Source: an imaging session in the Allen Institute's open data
# One picture, hundreds of times: the visual cortex of an impatient mouse

This mouse was learning to lick when a picture changed, and she could not wait. Every premature lick postponed the change, so a picture meant to flash a handful of times could flash a hundred times or more. The longest run was 342 flashes, over four minutes. Her impatience created an experiment on what visual cortex does when nothing new happens on the screen.

The cortex did not settle. Every several seconds, the response to the unchanged picture jumped from one set of neurons to another, across the imaged depths at once, perhaps because her eyes moved. These jumps partly resembled a real change of picture, yet they had little effect on her licking. The tissue was also sharply stratified. One plane held the fastest visual responses, while in the next plane down most cells dipped after each picture vanished and recovered before the next.

## The circuit and the experiment

Primary visual cortex (V1) receives the retina's signals through the thalamus. Thalamic input arrives mainly in layer 4 and passes to layers 2 and 3, where excitatory neurons drive one another and a minority of inhibitory neurons restrains them. Each cell responds to particular features in a small part of the visual field. Its response also depends on recent stimulation and on whether the animal is moving.

The mouse, a six-month-old female, made the fast calcium indicator jGCaMP8s in excitatory and inhibitory neurons alike, concentrated in their cell bodies. A two-photon microscope followed 3,146 cells in eight stacked planes, each 400 µm wide, at recorded depths of 38 to 296 µm and 10.7 frames per second. Activity is given as ΔF/F, the percentage rise in a cell's fluorescence above its baseline. Cell types were not identified.

For an hour, one of eight natural pictures flashed for 250 ms, followed by 500 ms of grey. Licking just after a change earned water. Five minutes of grey screen came before and after the task, and a 30-second film then played ten times. This was an early stage of training with natural pictures.

She ran for 90% of the task and aborted 1,401 of 1,500 trials by licking early. Only 87 changes occurred in 4,804 flashes, and 58% of all flashes belonged to runs of 100 or more. She could see the changes: she licked after 84% of scored changes, against 34% of repeats that followed a comparable pause in licking. Her licking to repeats fell from 41% in the first 36 minutes to 24% afterwards. All 13 of her misses also came in that later period, so fading thirst could explain the fall as well as growing patience.

All measurements below come from this one session. Other people's results are cited, and the mechanisms are interpretations.

## Few cells answer each picture

Each picture strongly and selectively drove 1.4–3.9% of the cells. In all, 21% of cells were picture-selective in this strict sense. They had clear but not exclusive favourites, the second-best picture typically evoking about a third as much as the best. Weaker preferences were detectable in about half of the population. Missing the strict standard did not make a cell blind: the film reliably modulated 64% of the cells that were not picture-selective.

Strong bursts of activity were infrequent. The median cell produced 5.6 large calcium transients per minute, each about 0.3 s wide and roughly doubling its fluorescence. The middle 80% of cells ranged from 0.7 to 15 per minute. About 5% of cells rose clearly above noise on a repeated flash, and 8% on a change. Even a selective cell typically did so on only 17% of the repeats of its own picture, although weaker firing would have been lost in the noise.

Together the cells were almost infallible. One flash's activity identified the picture 99.5% of the time, in runs the read-out had not been trained on. Narrow tuning and a high firing threshold probably make each cell an occasional witness, with reliability coming from their number.

## An unchanging picture jumps between groups of cells

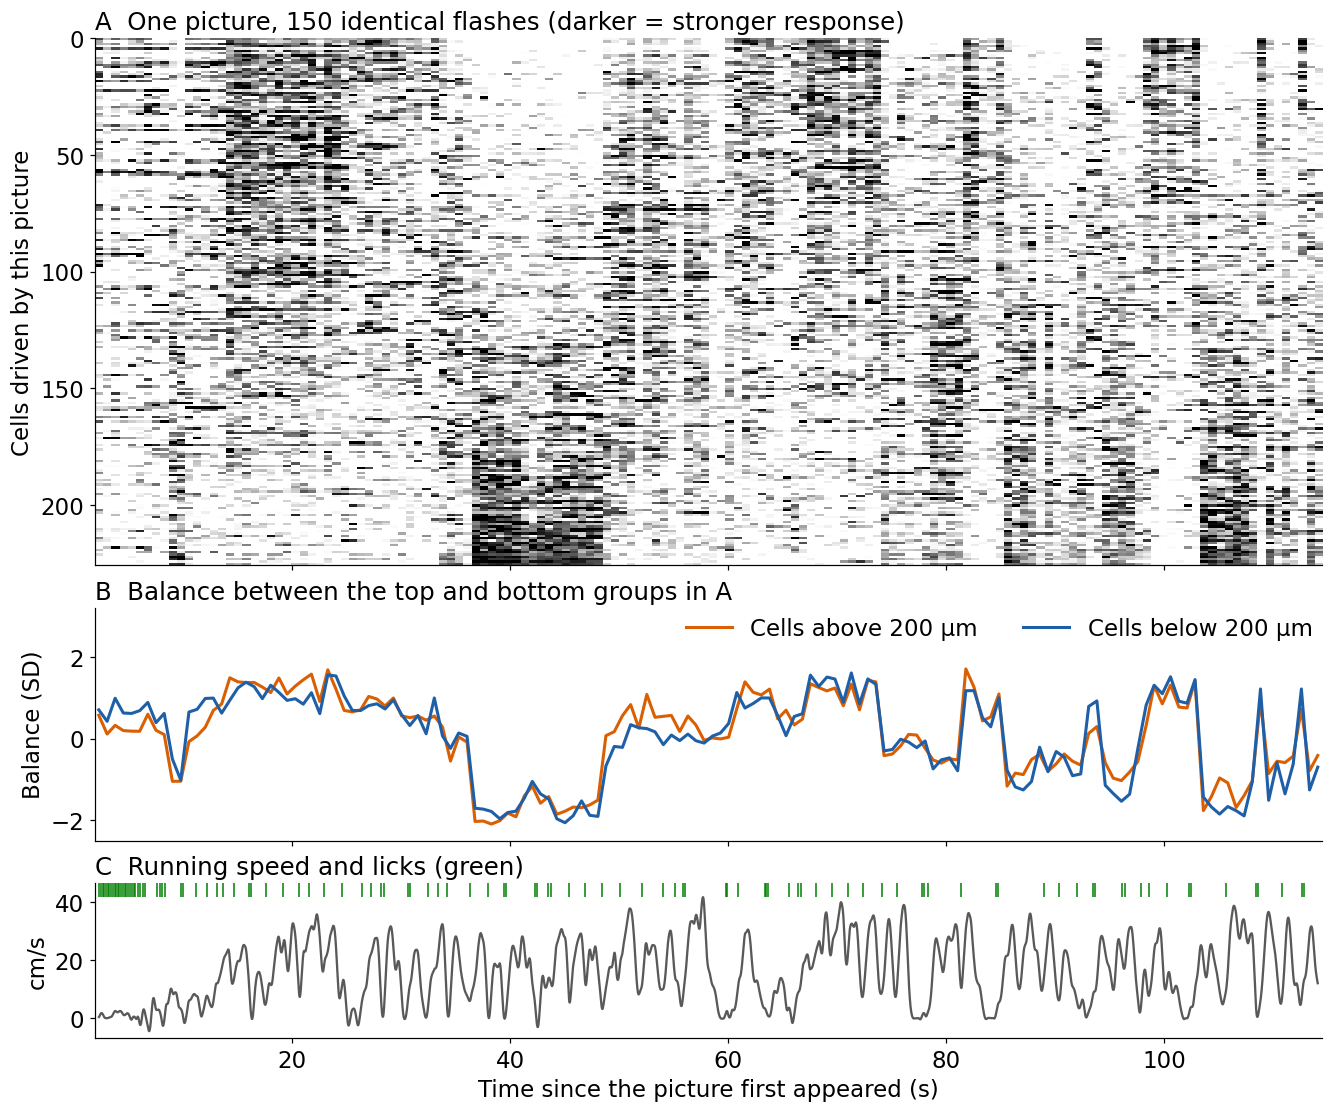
The figure shows a particularly clear case, following 226 cells that responded at least moderately to one picture through 150 identical flashes. One group responds for several seconds and then falls quiet, and another takes over between one flash and the next. The cells were ordered using other runs of the same picture, so the same groups recur.

The balance between the groups was shared across depth. Measured independently in cells above and below 200 µm, it had correlations of 0.76–0.94 for seven of the eight pictures, where mismatched times gave at most 0.26. Agreement was weaker for the eighth. Across the seven, 63% of responses differed more than twofold between the upper and lower thirds of the balance, against 7% by chance.

The balance moved in steps. The largest tenth of its flash-to-flash movements carried 75% of their variance, compared with 44% for ordinary random wandering. A large jump came about every 7.5 s. It landed on a range of levels, so this was not a simple two-way switch. Successive flashes normally evoked population patterns that correlated at 0.48. Across a jump this fell to 0.22, not far above the 0.14 across a real change of picture.

This was a specific kind of shared variability. Over all pairs of cells, flash-to-flash fluctuations were only weakly correlated: 0.05 on average, and barely higher between neighbours. Among picture-selective cells, however, the balance predicted 12% of the response variance, while running and licking predicted under 5%.

Running speed was related to the balance, with correlations of about 0.1 to 0.5 depending on the picture, but did not account for it. With running and licking allowed for, upper and lower cells agreed at 0.80–0.95 for all eight pictures. Movement of the brain out of focus is also a poor explanation, since it would brighten or dim a cell whatever was on the screen. A cell's raw brightness typically shifted by 10% with the balance during its own picture, and by only 2% during other pictures.

One variable seemed to govern the jumps for every picture. Cells with no clear picture preference revealed the balance during the grey gap before a flash, even for a picture their read-out had never been fitted to (correlations of 0.46–0.71). Their signal kept stepping through the minutes of blank screen, when upper and lower cells still agreed at 0.75–0.84.

My best guess is that the variable is eye position. Head-fixed mice make abrupt, almost exclusively horizontal eye movements averaging about 7° (King et al., 2023, eNeuro). Each would slide the picture onto a different set of receptive fields and leave it there. On a blank screen, the monitor's edges or a non-visual eye signal could keep the variable visible in V1. No eye measurements were available, so switching generated within the brain remains possible. Either way, part of what looks like unreliability in a single cell is an orderly, shared change of state.

## The change signal does not explain the mistakes

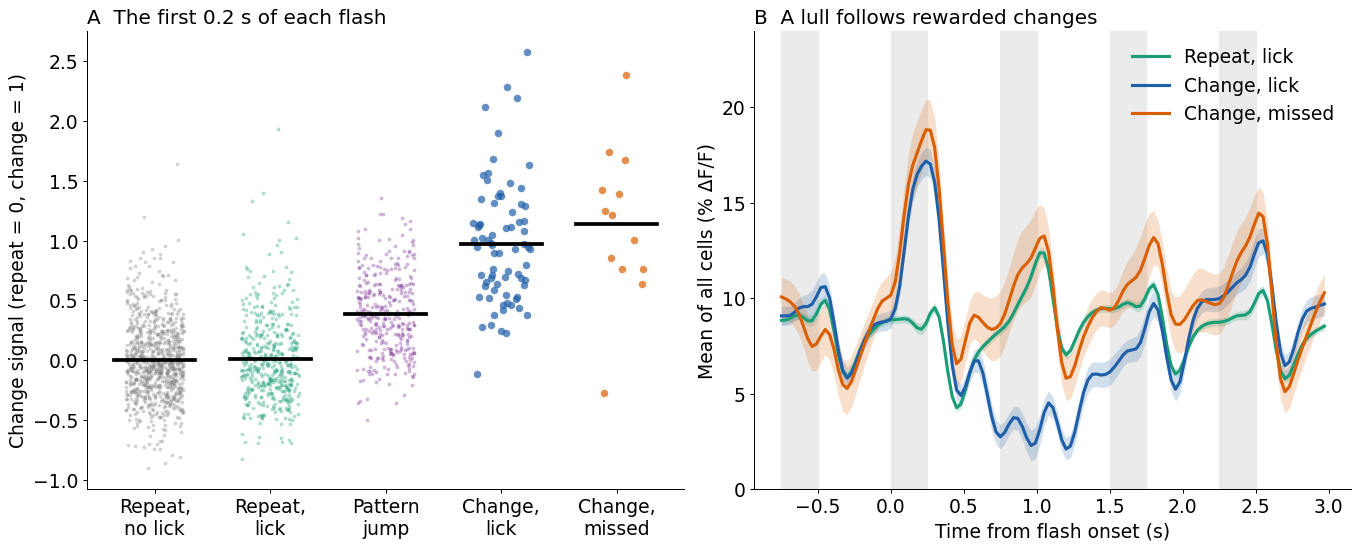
A new picture evoked a distinctive pattern within about 0.2 s, ahead of the typical lick at 0.33 s. This change signal separated changes from repeats with a score of 0.96, where 0.5 is chance and 1 is perfect. The left panel scales it so that an ignored repeat averages 0 and a change averages 1.

If premature licks were false perceptions arising here, they should follow change-like activity. They did not. The signal averaged 0.01 on 472 repeats that drew a lick, and it distinguished them from ignored repeats at chance level. Nor did the cells fail on the 13 changes she missed. The signal then averaged 1.14, statistically indistinguishable from the 0.98 on changes she licked to.

The jumps provide a natural test from the other direction. They raised the change signal to 0.39, as expected if they deliver the picture to less adapted cells. Yet she licked on 32% of jumps and 33% of steady repeats. The 63 jumps that followed a long pause in licking may have tempted her slightly (41% against 33%), but far less than real changes did.

Her premature licks were still tied to the flashes. They began a median of 0.35 s after onset, almost the same delay as correct licks. Other aspects of early V1 activity predicted them modestly, with a score of 0.66, but she braked before licking, and wheel speed alone scored 0.78.

The likely arrangement is that the flash tells the mouse when to lick, while circuits elsewhere set her readiness to gamble. Those circuits may discount changes caused by her own eye movements, or may need a stronger signal than a jump provides. This small patch of V1 cannot distinguish the two.

## A lull follows the rewarded stop

After a rewarded change the population went quiet, as the right panel above shows. Between 0.7 and 1.4 s, mean activity was 3.5% ΔF/F, down from 8.6% beforehand. Activity fell significantly in 32% of cells and rose in 2%. Missed changes produced no such lull.

The lull exaggerates adaptation. After a rewarded change, the second flash lifted picture-selective cells from their level in the preceding gap by only 20% as much as the first flash had. After a miss the figure was 58%. A single repeat therefore nearly halved the response even without reward, and the lull removed most of what remained.

Stopping seems to matter more than water itself. She normally braked from about 20 to 4 cm/s to drink, and on the 11 occasions when she was already nearly still there was no lull. Stopping is not the whole account, because 132 similar unrewarded stops produced a fall less than half as large. Locomotion is known to raise the gain of V1, so a sudden loss of that drive probably contributes. Blinking or a change of arousal during drinking might supply the rest.

## Neighbouring depths do different things

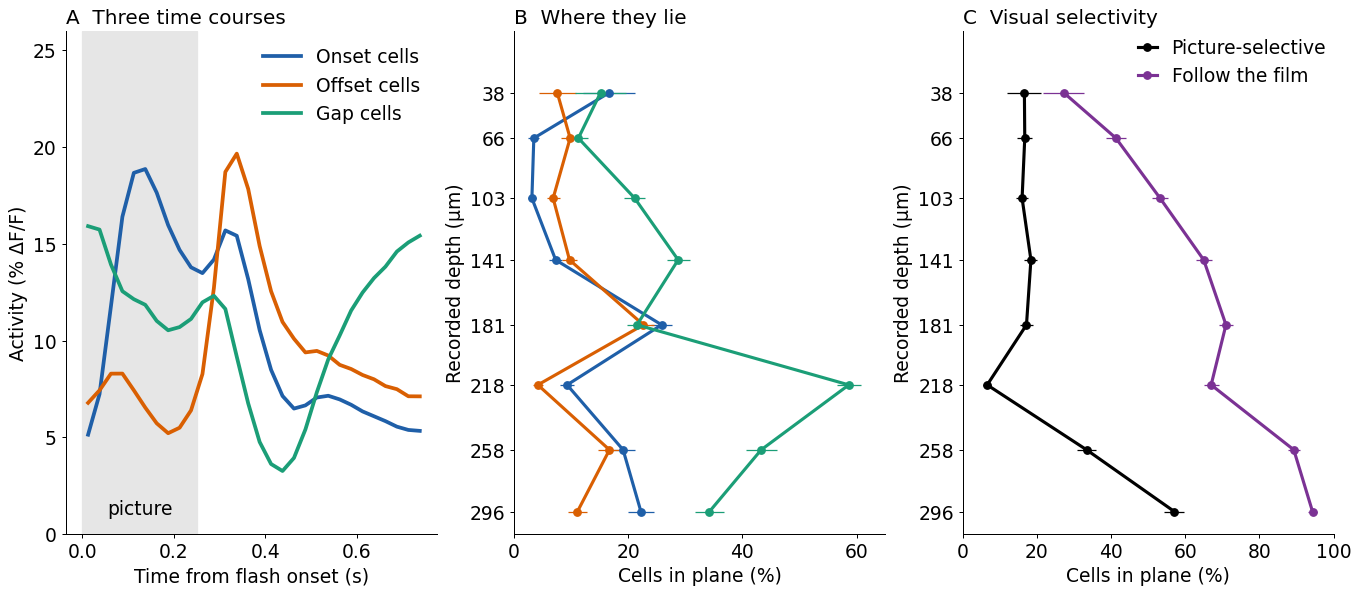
About half of the cells followed at least one of three broad time courses. Onset cells (13% of the population) rose within about 0.1 s of a picture appearing. Offset cells (11%) fired as it vanished. Gap cells (31%) climbed during the grey interval. The proportions did not change smoothly with depth.

The plane at 181 µm marked the beginning and end of each flash. Onset cells made up 26% of it and offset cells 23%. Its selective cells reached half their early response at about 55 ms, compared with 78–86 ms in every other plane. The plane at 141 µm was scanned at the same instant and took 80 ms, so scan order cannot explain the lead.

The next plane, at 218 µm, was very different. Only 9% of its cells were onset cells and 4% offset cells, while 59% were gap cells. They were the most active on a blank screen, and 67% followed the film. Just 7% were picture-selective by their level of activity during the picture, against 16–18% in all the planes above. Their preferences showed instead in how far each picture moved them from their level in the gap. By that measure 31% were selective, close to the 35% at 181 µm.

Below this, picture selectivity rose to 33% at 258 µm and 57% at 296 µm, and the deepest plane led by either measure. Sixty cells from it identified the picture on 93% of flashes, whereas sixty from 218 µm managed 52% and sixty from a shallower plane about 60–70%. The share of cells following the film climbed from 27% in the top plane to 94% in the bottom one.

Deep imaging favours bright, active cells, but that cannot easily produce this contrast. The deepest plane held 190 selective cells, against 35 in the more populous plane at 218 µm. Among cells with similar measurement noise, the fractions were 54% and 6%.

Fast onset and offset responses suggest fairly direct thalamic input, and the strong selectivity lower down suggests a different stage of processing. The order does not fit a textbook depth chart, however. Layer 4 is usually placed deeper than 181 µm, and the cell bodies in the two lowest planes looked larger than those just above (12.5 against 10.6 µm). The recorded depths may understate the true ones, so I leave the layers unnamed.

## A third of the cells climb in the gaps

Gap cells dipped twice in each cycle, moderately during the picture and more deeply about 0.2 s after it ended. They then rose from 5% to 15% ΔF/F in the quarter-second before the next flash. The deep dip, more than any preference for grey, set them apart: at 218 µm they averaged 15% during the picture and 12% across the whole gap. Gap cells were also the main victims of the lull after reward, which affected 58% of them and 20% of other cells.

Their rhythm was not simply that of the legs, although the mouse slowed by about a quarter at each flash. About three-quarters of the rise remained when she stood still. It was unchanged on flashes without a lick, and it was more than twice as large in the cell bodies as in the surrounding tissue.

In trained mice doing this task, ramping before familiar pictures was prominent in VIP interneurons, a small inhibitory class, and rare in excitatory cells (Garrett et al., 2020, eLife). VIP cells are far too scarce to make up 59% of a plane, so most gap cells here are probably excitatory. The faster indicator, the sampled depths, the early training stage or a different criterion could account for the difference.

A rise before a predictable event invites the word anticipation, but a simpler reading fits. On a prolonged blank screen these cells averaged 13% ΔF/F, close to the top of their climb. They are probably steadily active neurons recovering, with a slight overshoot, from inhibition recruited mainly by the picture's disappearance. No flashes were omitted in this session, so expectation could not be tested directly.

## Each picture leaves a trace lasting minutes

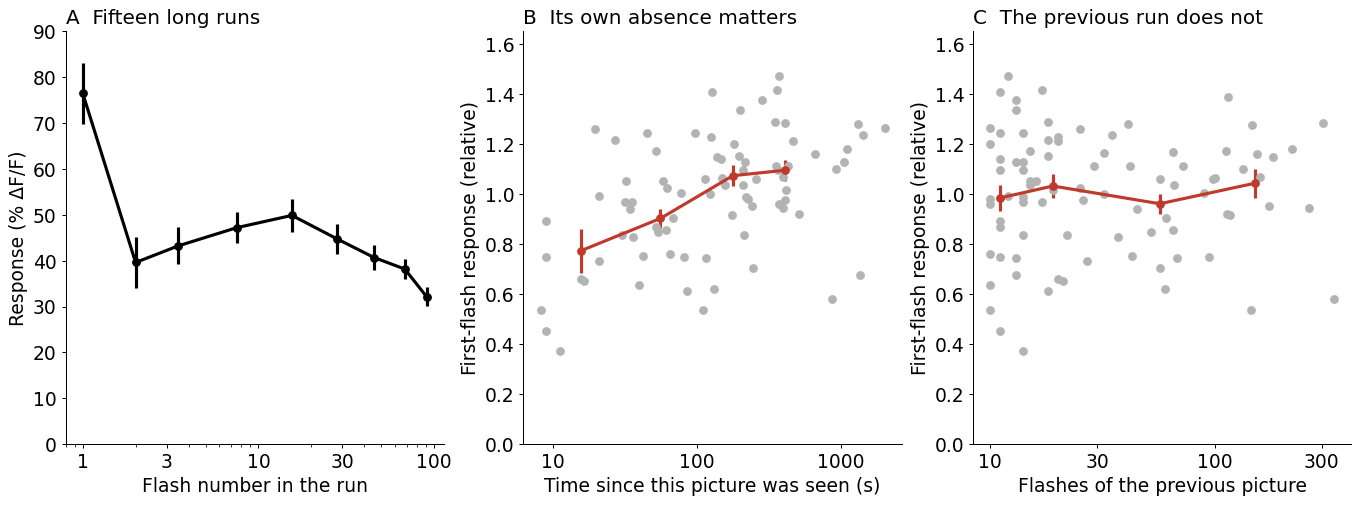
Long repetition weakened the response without erasing it. In 15 runs of at least 100 flashes, selective cells rose 76% ΔF/F above their usual level on the first flash, 50% on flashes 11–20 and 32% on flashes 81–100. Each of these runs began with a reward, so the lull deepens the dip at the second flash. Beyond the 200th flash, the population still identified the picture 94% of the time.

The slow decline appeared in 13 of the 15 runs and persisted when only running periods were compared. Its size is uncertain, because background activity also sank as the last reward receded. Measured from the gap before each flash, the decline was 18% instead of 36%, and statistically marginal.

Recovery gave clearer evidence of a memory specific to each picture. A picture returning within 30 s evoked 0.77 of its average first-flash response. One that had been absent for more than four minutes evoked 1.09. The relationship held across 80 returns (rank correlation 0.45) and survived allowance for running speed and time in the session.

The length of the preceding run made no detectable difference to that first response. A new picture evoked 1.01 of its average after 20 or fewer flashes of the old one, and 1.04 after 100 or more. A circuit building an ever firmer prediction should have been more surprised after the longer run. These cells behaved as though each picture's own pathway tired with use and recovered with rest, although any prediction completed within ten flashes would have been missed.

Depressing synapses have been proposed as the seconds-long memory behind this task (Hu et al., 2021, PLoS Computational Biology). The trace here lasts longer, resembling the picture-specific repetition effects that persist for minutes in monkey V1 (Peter et al., 2021, Cell Reports). It did not accumulate into general fatigue. First-flash responses were as large late in the hour as early, though the pattern for a given picture drifted modestly, correlating at 0.55 between runs under five minutes apart and 0.42 between runs more than 45 minutes apart.

## What this cortex offers the learner

This patch of V1 already supplied what the task requires: a nearly unambiguous identity for each picture and a prompt signal when it changed. That message rode on shifting groups of cells, on a memory of recent pictures and on the animal's own stops and starts. Her errors bore no detectable relation to the change signal. What she had left to learn was probably restraint, in circuits beyond the ones imaged here.

